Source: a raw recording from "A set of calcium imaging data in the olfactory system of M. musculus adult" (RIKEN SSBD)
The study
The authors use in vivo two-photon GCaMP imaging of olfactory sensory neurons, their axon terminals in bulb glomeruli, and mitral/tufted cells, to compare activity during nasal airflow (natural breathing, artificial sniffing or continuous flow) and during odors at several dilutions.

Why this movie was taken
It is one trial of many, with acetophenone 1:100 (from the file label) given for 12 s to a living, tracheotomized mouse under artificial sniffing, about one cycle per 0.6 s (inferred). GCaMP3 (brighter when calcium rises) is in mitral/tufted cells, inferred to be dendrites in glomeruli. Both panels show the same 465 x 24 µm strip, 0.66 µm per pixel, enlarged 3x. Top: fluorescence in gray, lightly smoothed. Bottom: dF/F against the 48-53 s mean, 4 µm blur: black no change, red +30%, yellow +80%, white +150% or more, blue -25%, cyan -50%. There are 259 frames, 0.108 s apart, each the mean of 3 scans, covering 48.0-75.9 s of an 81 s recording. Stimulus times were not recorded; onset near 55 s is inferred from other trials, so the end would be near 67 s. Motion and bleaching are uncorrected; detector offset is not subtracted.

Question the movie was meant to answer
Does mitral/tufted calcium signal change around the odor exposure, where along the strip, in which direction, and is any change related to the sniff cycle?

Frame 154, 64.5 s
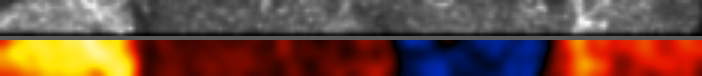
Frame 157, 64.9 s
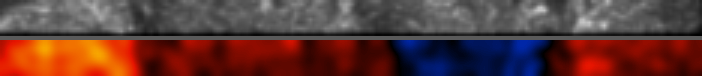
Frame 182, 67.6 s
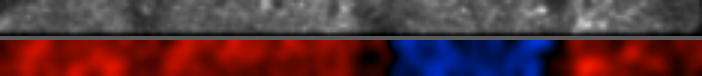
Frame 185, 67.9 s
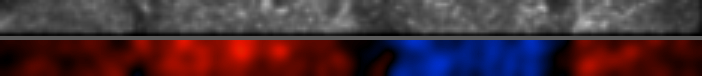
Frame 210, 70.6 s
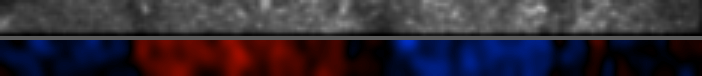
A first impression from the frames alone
Middle tufts gain calcium after odor offset: an OFF-type response rather than a slowly fading tail. Seen: late in the odor the middle tufts have sagged to roughly 10-17% (61.3-64.9 s). After the first domain collapses they are clearly stronger again. At 70.3, 71.9 and 72.7 s the half nearest the first domain approaches the +30% step of the map, more than at 63.9 or 66.3 s, and it fades only after about 73 s. The notes call this outlasting excitation, but a tail should not grow once its drive has stopped. Inference: release from lateral inhibition when the first domain falls silent, slow recurrent or metabotropic excitation, or a true sensory OFF response. The wide gap returns to baseline over the same period, which argues against a shared brightness change.

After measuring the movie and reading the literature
Neighbouring smell-map region brightens when the odor stops
In one imaged strip of a mouse olfactory bulb, the part of the output-cell region nearest the strongest odor response grew brighter within one artificial sniff of that response ending and faded over several seconds, in all four repeats; the cause was not tested.

Three results limit the claim. The far half of the middle region falls after odor in 4 of 4 trials. A three-sniff comparison beats placebo in only 2 of 4, and not in the main movie. No test here can identify inhibition.

What remains is specific. In the half nearest the strongly driven first domain (M1), calcium at 68-73 s exceeds that at 62-66 s in 4 of 4 trials (main movie 0.25 to 0.30). In the sniff cycle in which the first domain collapses, M1 jumps by 0.10-0.12, more than any single-cycle step in late odor, baseline or after odor, again in 4 of 4; the main movie's margin is narrow, 0.098 against 0.082. It then fades over about ten cycles. A small creep precedes the jump. A passively decaying tail does not step upward. The most reliable place is a small spot at px 205, which passes both tests in 4 of 4; outside the spots the step is brief.

Processing is unlikely to have made this. Averaging three scans and smoothing cannot give one half the opposite sign. Registration changes nothing, in-plane shift explains 1-3% of the map, and light from the first domain would fall, not rise. A focus change cannot be excluded from one plane.

Mechanism is inference. During odor, M1 swings nearly opposite to the first domain within each sniff in 4 of 4. After offset its dips gain more than its peaks in 4 of 4, but significantly in only 2, and an envelope measure gives nearly equal gains. Release from inhibition leads at 0.4. Against it, cycle means of M1 and the first domain rise and fall together during odor (r 0.22-0.58), and domain B is not released when the first domain stops. Late-phase excitation would also look antiphase. Lingering odor at a more effective concentration (0.25) and rebound or OFF cells at the spots (0.2) stay open. Lower dilutions, pharmacology and sensory-terminal imaging would be needed.

The source paper could not be opened; its supplement may plot these traces. OFF responses are known: the nearest paper opened, PMC4219419, reports them occasionally in mitral cells and in none of almost 1000 external tufted pairs. What is left as new is a step tied to a neighbour's collapse, in a region that swings antiphase to it, seen in one strip of one animal with one odor at one dilution.

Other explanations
1. Falling concentration: lingering odor passes back through the range that best drives M1. About 0.25. For: weak sniff lock remains in M1 after offset (about 0.02-0.045); pre-offset creep; onset transient then sag. Against: one-cycle step; M1 follows the first domain at onset by 0.11-0.22 s in 4 of 4, no sign of higher sensitivity.
2. Intrinsic rebound or OFF-type cells or processes at the spots. About 0.2. For: px 205 is the only place beating all placebos on both tests in 4 of 4, and the sustained part is weak outside spots (five-sniff 0.006-0.045). Against: the spot-free part also steps in 4 of 4.
3. Slow recurrent or metabotropic excitation alone. About 0.05. Explains the tail, not the step.
4. Focus change. About 0.1. For: the change correlates with bright structures (r 0.34-0.49), which real signal would also do; axial movement cannot be measured from one plane. Against: coincidence with collapse in 4 of 4, repeatable map, M2 structures not rising.
5. Light bleeding from the first domain. Rejected: wrong sign at offset and in phase.
6. Monotonic tail. Does not fit M1's step; adequate for M2.

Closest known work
NEAREST OPENED: PMC4219419 (in part): two-photon calcium in mouse bulb; mitral cells occasionally show off-responses, rare in glomerular interneurons, none in almost 1000 external tufted cell-odor pairs. Same: offset rise in bulb output neurons. Differs: somata; the passages read show no step tied to a neighbour's collapse and no sniff antiphase. That pairing is what is left as new.
PMC3578271 (opened in part): juxtaglomerular neurons with transient calcium rise at offset. Differs: bulk dye, single cells.
PMC6397952 (opened in part): mitral/tufted units respond to concentration decrements. Differs: concentration steps, no imaging map in the passages read.
PMC8127944 (opened in part): includes 1 s after the plume because inhibition can cause rebound in tufted cells (citing Cavarretta 2018); a method choice.
PMC8059884 (opened in part): glutamate onto M/T dendrites can return slowly after offset; a tail, not growth.
PMC6597857 (opened in part): inhalation-linked suppression in M/T cells, 2-9% of pairs; no offset step in the passages read.
PMC3610170 (opened in part): apparent offset responses from sniff bursts in awake mice; does not fit the steady 1.67 Hz rhythm here. PMC11908152 (opened in part): interglomerular normalization model. PMC6367436 (not opened, abstract only): lateral inhibition from a handful of glomeruli.

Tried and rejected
Went against the reading: far half falls in 4 of 4 and whole middle flat in the main movie; three-sniff placebo test failed in 2 of 4, main movie included; positive first-M1 coupling during odor in 4 of 4; dip excess significant in 2 of 4, one interval not computable; envelope gains nearly equal; B not released. My earlier draft said the dips 'fill most' without these limits; narrowed.
Did not explain the effect: registration, saturation, in-plane motion, shared brightness, bleed-through. A first registration script failed. The phase method finds cases that are visible: the first domain (0.34-0.36) and air-driven B (0.055-0.068).
Processing: frames average 3 scans, are lightly smoothed, 8-bit with fixed contrast; only 48-76 s is shown. Averaging blurs timing below 0.1 s and 9 frames per 5 s of sniffing cycle sets coarse phase, but cannot create an opposite-sign step in one half. The undisclosed detector offset changes percentages, not sign. The excerpt hides recovery after 76 s.

